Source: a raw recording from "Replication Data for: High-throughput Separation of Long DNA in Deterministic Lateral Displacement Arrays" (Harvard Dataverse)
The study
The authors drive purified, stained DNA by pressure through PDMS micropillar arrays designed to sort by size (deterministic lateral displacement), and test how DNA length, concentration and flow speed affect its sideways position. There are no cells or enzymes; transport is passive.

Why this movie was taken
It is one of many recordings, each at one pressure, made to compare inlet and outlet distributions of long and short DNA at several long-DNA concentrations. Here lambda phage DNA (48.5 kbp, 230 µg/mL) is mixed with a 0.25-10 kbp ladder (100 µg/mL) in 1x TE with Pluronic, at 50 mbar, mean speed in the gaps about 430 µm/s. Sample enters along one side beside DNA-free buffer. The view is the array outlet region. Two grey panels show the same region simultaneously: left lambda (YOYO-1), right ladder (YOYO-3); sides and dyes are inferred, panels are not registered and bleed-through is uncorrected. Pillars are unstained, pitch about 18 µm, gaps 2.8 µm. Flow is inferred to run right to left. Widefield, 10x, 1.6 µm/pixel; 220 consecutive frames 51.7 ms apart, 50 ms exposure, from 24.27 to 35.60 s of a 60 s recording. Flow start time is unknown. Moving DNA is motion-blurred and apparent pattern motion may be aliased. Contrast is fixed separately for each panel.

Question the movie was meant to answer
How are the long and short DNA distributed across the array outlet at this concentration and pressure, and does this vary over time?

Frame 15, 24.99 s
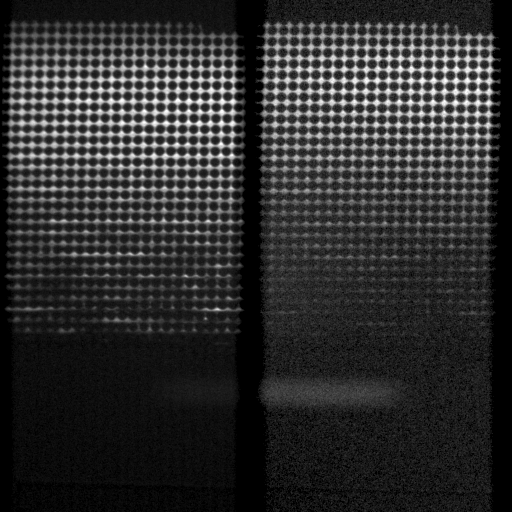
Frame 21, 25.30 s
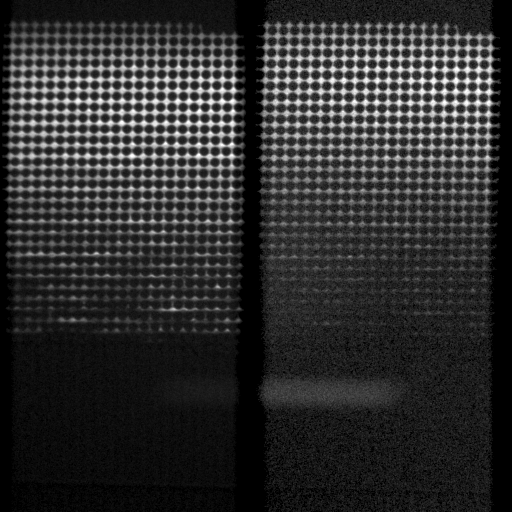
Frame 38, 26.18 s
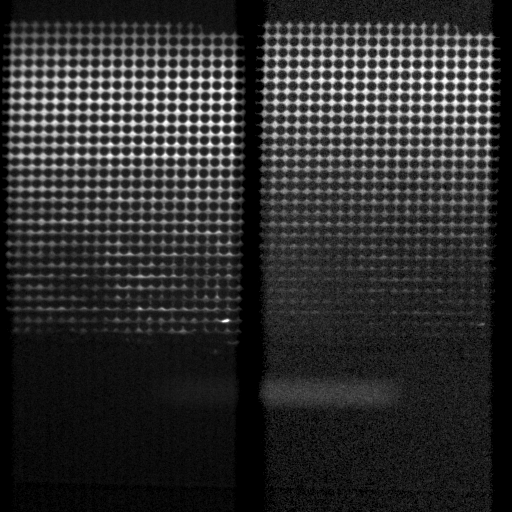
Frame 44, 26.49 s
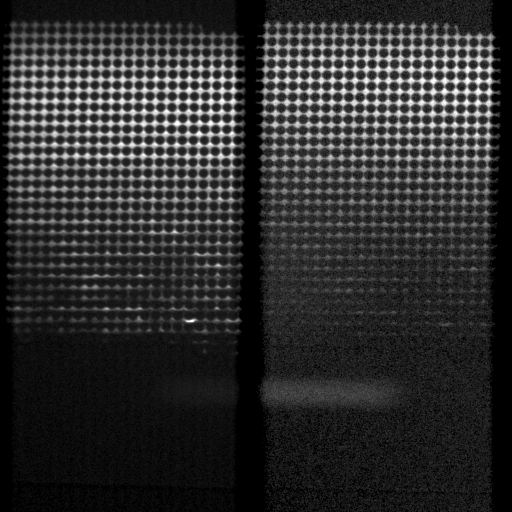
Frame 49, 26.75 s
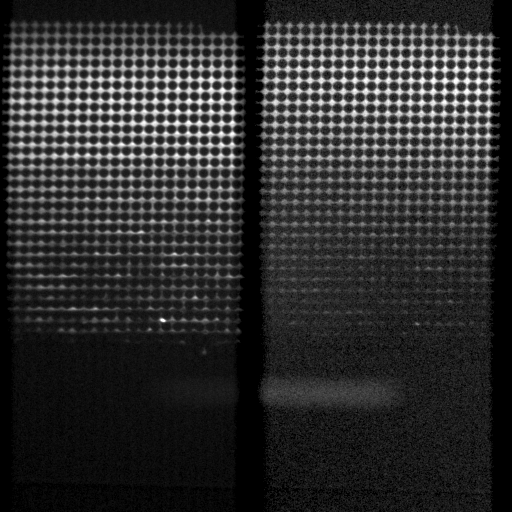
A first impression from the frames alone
DNA load shifts between single lanes over seconds while the total and the mean position stay fixed. Steady lateral displacement should give a smooth, constant profile with only molecule-counting noise, which should be small in dense lanes. Here individual lanes in the well-filled half change by 10-30%, some neighbours in opposite directions. The eleventh lane falls by about a third from its peak at 25.4 s, and the sixth swells and drains between 31 and 35.6 s. Over the same time, summed lambda signal changes by under 1% and its centre by under 0.3 row. DNA crosses the view in roughly 1.7 s, so a change lasting 4-10 s corresponds to a lane-wide streak about a millimetre or more long. That is far longer than a molecule or a local tangle and points to slow redistribution between lanes upstream. Elastic flow fluctuation of the semidilute lambda solution is one candidate: shear in the gaps is high (about 430 µm/s across 2.8 µm) and the solution is probably viscoelastic. Fluctuating inlet streams or a partial upstream blockage could do the same. A slow lane-scale instability hidden under a steady average would limit sorting resolution.

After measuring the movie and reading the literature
Long DNA streaks drift through sorting-array lanes
In two low-pressure recordings, one with concentrated and one with dilute long DNA, single lanes of a DNA-sorting pillar array slowly brighten and dim as DNA-rich and DNA-poor streaks, already present where they enter the view, drift through it; what makes the streaks was not seen.

What was not tested comes first: no inlet recording, tracer beads or matched pressure was available, so what makes the streaks below is inference.

Long phage DNA leaving a sorting array should, in steady flow, fill each lane between pillars at a constant level. Here it does not. I traced 30 lanes per panel over 220 frames. The two lanes named by the first reader are real: each loses about 35% of its peak. Of 23 adequately bright lanes, 14 vary slowly by more than 3% CV, while total lambda signal varies by 0.58%.

The changes belong to the DNA, not the camera. In 21 of 23 lanes the slow signal at the left edge follows the right edge, so a change lasting 4-10 s is a streak of about 1-2 mm. In 22 of 23 lanes it is at least twice what frame-shuffled noise gives.

Two parts of the description need correcting. The large changes are in thinly filled lanes: 7% peak to trough in the twelve well-filled lanes, 44% in the outer ten. And swapping between neighbours is not supported: a few pairs are opposed, but neighbours on average vary slightly together, and lambda's total is not significantly steadier than independent lanes would give. Compensation in the ladder panel is only suggestive.

The most informative comparison is dilute lambda at 100 mbar. All 18 lambda lanes vary slowly by more than 3%, and 13 of 18 show clear travel, though molecules there hardly overlap. The concentrated sample at 10 mbar has 0 of 19 such lanes, and at 1000-2000 mbar fluctuations are mostly fast. I infer that uneven concentration enters the view from upstream and is carried along (about 0.6).

Several measurements pull the other way. Fluctuation is 1.18 times larger at the exit than at the entry edge (1.49 in the dilute movie), so carriage may not be purely passive. The near-steady 10 mbar movie fits a speed threshold as well as diffusive smoothing. Ladder signal follows lambda beyond a fixed 0.3 bleed-through in 14 of 21 lanes, though dye exchange is possible. The dilute movie averages far fewer molecules and has a different pressure. A weak elastic contribution (0.22) therefore stays open.

The paper reports instabilities at mm/s for longer DNA and calls dilute and slow semidilute streams stable. The same group later reported 1/f concentration noise in pillar arrays below the wave regime (PMC10893274), the nearest known result. What is left as new is modest: travelling, lane-confined streaks in 2 of 5 movies. Inlet recordings, both concentrations at one pressure, single-dye controls and tracer beads would settle the source.

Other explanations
1. Weak elastic (viscoelastic) lane-scale fluctuation of the semidilute solution. For: De by the paper's formula and about 1 s relaxation is of order 40 at 430 um/s (inference); nearly absent at 10 mbar (0 of 19 lanes above 3%); growth across the view; ladder follows lambda. Against: 18 of 18 dilute lambda lanes also fluctuate (C/C* about 0.07); slow, unlike the fast changes at 1000-2000 mbar; the paper calls semidilute T4 streams stable at 630 um/s. Probability 0.22.
2. Fouling or partial blockage upstream diverting flow between lanes. For: opposed pairs such as 13/14. Against: no systematic neighbour compensation in lambda. It could also be a source within the favoured explanation. Probability 0.1.
3. Finite-number noise of molecules or bundles as the whole account. Individual streaks plainly contribute in dim lanes, more so in the dilute movie, but white noise fails in 22 of 23 and 17 of 18 lanes. Probability 0.06.
4. Imaging artefact (lamp, focus, drift, aliasing, display scaling). Disfavoured: total CV 0.58%, opposite signs across lanes, travelling fronts, empty-region SD 0.0002 in the main movie. Probability 0.02.
5. Bleed-through as the reason both panels agree (not a rival for the lambda result). Sufficient in the dilute movie: slope about 0.10-0.22 in lanes 8-18, correlation mostly small after subtracting 0.17 (lane 10 keeps r 0.54). In the main movie slopes run from 0.70 (lane 13) to 0.18-0.26 (lanes 26-30), which one constant fraction cannot give.

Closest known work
Nearest: PMC10893274 (opened, passages; same group). Lambda DNA at 400 ug/mL in pillar arrays: device-scale waves at high speed, 1/f concentration noise at low speeds without waves. Same: slow concentration fluctuation without waves. Differs: other array geometry, no sorting stream beside buffer, no lane-resolved streaks or dilute comparison in the passages read. Left as new: lane-confined travelling streaks in a sorting array, counted in one concentrated and one dilute movie. My data show slower-than-white noise over 0.05-3.3 s, consistent with 1/f; no spectrum exponent was fitted.
PMC9611613 (opened, source): same data set; fast stream undulation at mm/s in semidilute T4, low-speed and dilute streams called stable.
PMC10603618 (opened, introduction and passages): waves in triangular-pillar arrays with onset at De tens to hundreds. Differs: wave regime.
'Lane change in flows through pillared microchannels' (De et al., Phys Fluids 2017): seen only as a reference, not opened; relevant to the elastic rival by title.

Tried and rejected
Neighbour exchange: block variance and shifted-lane surrogates, not significant in lambda. White counting noise: rejected by Allan deviation with shuffled frames as control. Illumination, focus, drift: total CV, empty region, travelling signals. The dilute panel's background falls by 0.012 of a 0.141 offset; removing it lowers the 64-frame Allan deviation (0.100 to 0.073) but leaves 17 of 18 lanes above twice shuffled. Allan flatness is not a marker of this effect alone: the near-steady 10 mbar movie shows it too, at about half the amplitude (0.0145). Purely passive carriage: not shown, since exit CV exceeds entry CV. Slower flow in DNA-dense lanes: tracking there too weak (r mostly 0.1-0.3). Speed at 10 mbar: not measurable.
Could processing have made it? Smoothing, gamma and averaging over each lane's length cannot create travelling signals; lane averaging hides short streaks. Display contrast clips 0.04% of pixels high and none low in the left array. The 11.4 s excerpt covers only a few slow changes per lane, so their full duration and recurrence are unknown.

